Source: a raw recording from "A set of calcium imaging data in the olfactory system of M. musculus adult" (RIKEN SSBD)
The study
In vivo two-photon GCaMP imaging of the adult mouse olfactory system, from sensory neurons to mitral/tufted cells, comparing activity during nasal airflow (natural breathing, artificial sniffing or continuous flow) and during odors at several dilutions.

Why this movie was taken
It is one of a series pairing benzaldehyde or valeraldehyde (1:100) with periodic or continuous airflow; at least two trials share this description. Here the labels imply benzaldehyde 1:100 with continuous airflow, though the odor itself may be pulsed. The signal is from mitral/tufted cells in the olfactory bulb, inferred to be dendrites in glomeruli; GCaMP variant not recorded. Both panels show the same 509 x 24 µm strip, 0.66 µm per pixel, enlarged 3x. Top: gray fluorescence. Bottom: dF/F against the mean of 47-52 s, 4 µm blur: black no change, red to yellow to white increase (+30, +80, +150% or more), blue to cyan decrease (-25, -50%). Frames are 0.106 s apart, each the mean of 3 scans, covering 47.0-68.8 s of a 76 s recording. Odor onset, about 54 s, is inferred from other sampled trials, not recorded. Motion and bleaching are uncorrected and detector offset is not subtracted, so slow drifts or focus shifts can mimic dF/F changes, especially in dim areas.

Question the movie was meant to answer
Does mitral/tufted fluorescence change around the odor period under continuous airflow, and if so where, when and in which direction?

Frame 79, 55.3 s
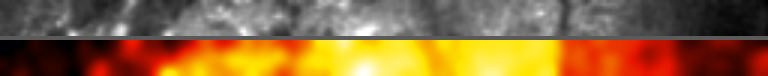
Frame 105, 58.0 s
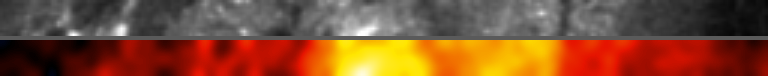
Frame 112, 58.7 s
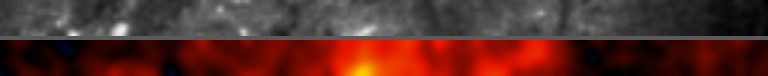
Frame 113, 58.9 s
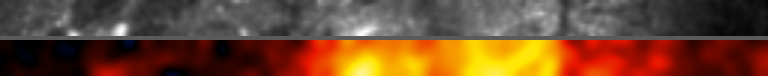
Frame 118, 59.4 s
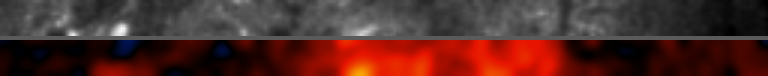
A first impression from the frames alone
One glomerulus switches after a single volley from a full response to a weak response that lags the foci. Seen: this patch matches or exceeds the foci in the first volley (about 130% at 55.4-55.5 s) and is near baseline by 56.3 s. After that it gives only about 15-20%, rising as the foci fall, 0.1-0.2 s late. The central foci keep almost full peaks on the same rhythm. Simple scaling of the first response explains the smaller size but not the later timing. Inference: fast receptor adaptation, depressed axon terminals, or early periglomerular inhibition followed by release could convert an amplitude response into a phase-shifted one. Notes report the same pattern in a second benzaldehyde trial.

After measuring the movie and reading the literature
Strong first odor response, then weak delayed ones
In two of two recordings with benzaldehyde under steady airflow, one odor-processing unit in a mouse's olfactory bulb answered the first burst of odor as strongly as its neighbours, gave no separate response to the second, and then gave only small responses about 0.15 seconds behind them, for a reason these recordings cannot identify.

What cannot be tested comes first: there is no sensory-terminal or glutamate imaging, drug block, concentration series or stimulus trace, so the cause is open. One test that could be run came out against my first reading: within trials, weaker responses are not generally later.

What is seen is solid. A patch left of the two strong foci behaves as a separate glomerulus. In the first odor volley it peaks as high as the foci, falls to baseline within about a second, makes no peak in the second volley, and then in 8 of 8 later volleys gives 11-17% of its first peak while the foci stay near full strength. This whole sequence occurs in 2 of 2 benzaldehyde continuous-flow trials and 0 of 4 others. All six movies appear to show one field in one animal.

The later peaks come 0.15 s (0.13 s in the repeat) after focus A. Deconvolution and stray-light subtraction leave 0.13-0.18 s. The shown frames average three scans and are 0.106 s apart; could that make the lag? A simulated in-phase copy with the patch's noise gave 0.007 s and never more than 0.059 s in 200 runs. Display clipping affects the first peak only and would understate it. The excerpt contains the whole odor period inferred.

Two corrections narrow the finding. The patch already starts about 0.07 s late in volley 1, so the lag grows rather than appears. And it is not the only late site: the right edge of the field lags by 0.15-0.17 s, though it was as late from the start. Growth after deconvolution is clear in the two benzaldehyde continuous trials (0.05 to 0.14-0.17 s) but small in the valeraldehyde ones (about 0.15 to 0.17 s) and absent in periodic valeraldehyde. One half-rise setting in the repeat also shows no growth.

The loss of amplitude is best explained by fast loss of drive: receptor adaptation, terminal depression or inhibition, which postsynaptic fluorescence cannot separate. That weaker drive also produces the added lag fits one periodic trial (rho -0.83) but is reversed in the benzaldehyde repeat (rho +0.89). Early inhibition with release, or a change in which dendrites are active, is therefore a live alternative for timing.

The kind of change is known: mitral/tufted spikes become smaller and later over sniffs (PMC4672005), and glomeruli differ in how their glutamate input adapts (PMC8059884). What remains new is the size, speed and skipped cycle in one glomerulus. The source paper could not be read, and its Figures 8 and S8 may plot these traces.

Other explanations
1. Stray light from the foci as the whole patch signal. For: some in-phase light must be present. Against: wrong phase; subtraction lengthens the lag; the lag map stops at the patch edge. 0.03.
2. Slow calcium clearance in the patch. For: an extra low-pass of 0.2-0.4 s gives 0.106-0.127 s, and the true indicator kernel is unknown. Against: patch decay after volley 1 is 0.27-0.28 s vs 0.25 s in the foci; deconvolution leaves the lag. 0.1.
3. Early periglomerular (GABA) inhibition followed by release. For: the patch is low while foci rise and rises while they fall; would not require amplitude and lag to covary. Against: no direct test; PMC8059884 found mitral/tufted suppression nearly always accompanied by suppressed glutamate input. 0.25 for the added lag.
4. Mixed dendrites: early (tufted-like) dominate volley 1, later (mitral-like) remain. For: first and later maps correlate at only 0.73 and 0.65 in 49 and 48, against 0.94 and 0.93 in 51 and 54. Against: weaker signals also lower correlation; 53 and 52 give 0.82 and 0.73; no cell type recorded. 0.15.
5. First-volley time underestimated by indicator saturation or a steep odor onset. Half-rise, less sensitive to peak clipping, still grows 0.06-0.07 to 0.11-0.18 s (49) and to 0.07-0.17 s (48; with tau 0.5 s and no stray-light subtraction there is no growth in 48). 0.12 as the main cause of growth.
6. Motion, bleaching or duplicate frames: unsupported. 0.02.

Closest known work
Nearest: PMC4672005 (opened). Awake-mouse mitral/tufted spikes; adaptation over sniffs lowers excitatory amplitude and delays responses, correlated with the effect of dilution. Same: smaller and later together. Differs: spikes, first vs seventh sniff, median delays 4-24 ms rather than about 100 ms, no skipped second cycle. Left as new: the size and speed of the change and the missing second response in one glomerulus with neighbours unaffected, in 2 of 2 Bz continuous trials.
PMC8059884 (opened): successive inhalations give adapting, facilitating or suppressive glutamate signals by glomerulus and odor; onset latencies differ by over 100 ms. Same: glomerulus-specific adaptation and latency. Differs: no cycle-by-cycle lag growth in the passages read.
PMC6597857 (opened): inhalation-linked latency diversity; feed-forward inhibition suggested for late responses; adaptation minimised.
PMC7378796 (opened): mitral phase shifts and GCaMP delay; not adaptation.
PMC7198493 (opened): OMP-deficient receptor neurons are silenced by repetitive stimuli.
PMC4585128 (not opened; abstract): slow habituation after 30 s odor reflects reduced peripheral input.

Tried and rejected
- Rejected: lag appears only after volley 1; about 0.07 s is present at onset.
- Rejected: depression or lag is confined to one glomerulus. Region r2 (x 640-690) falls from 1.9 to 0.6, focus B depresses in 54, and the right edge lags 0.15-0.17 s. My first draft missed the edge site.
- Rejected after checking: a general amplitude-lag link. It holds in 51 only and is reversed in 48. My first draft reported only 51.
- Stray light, deconvolution at three time constants, extra low-pass, motion, clipping, duplicates and simulated sampling do not explain the effect. Exception: one half-rise setting in 48 (tau 0.5 s, no stray-light subtraction) gives 0.07 s in both volley 1 and later.
- The airflow-driven phase of the patch before odor is -0.02 s relative to focus A in 51, so the patch is not always late.

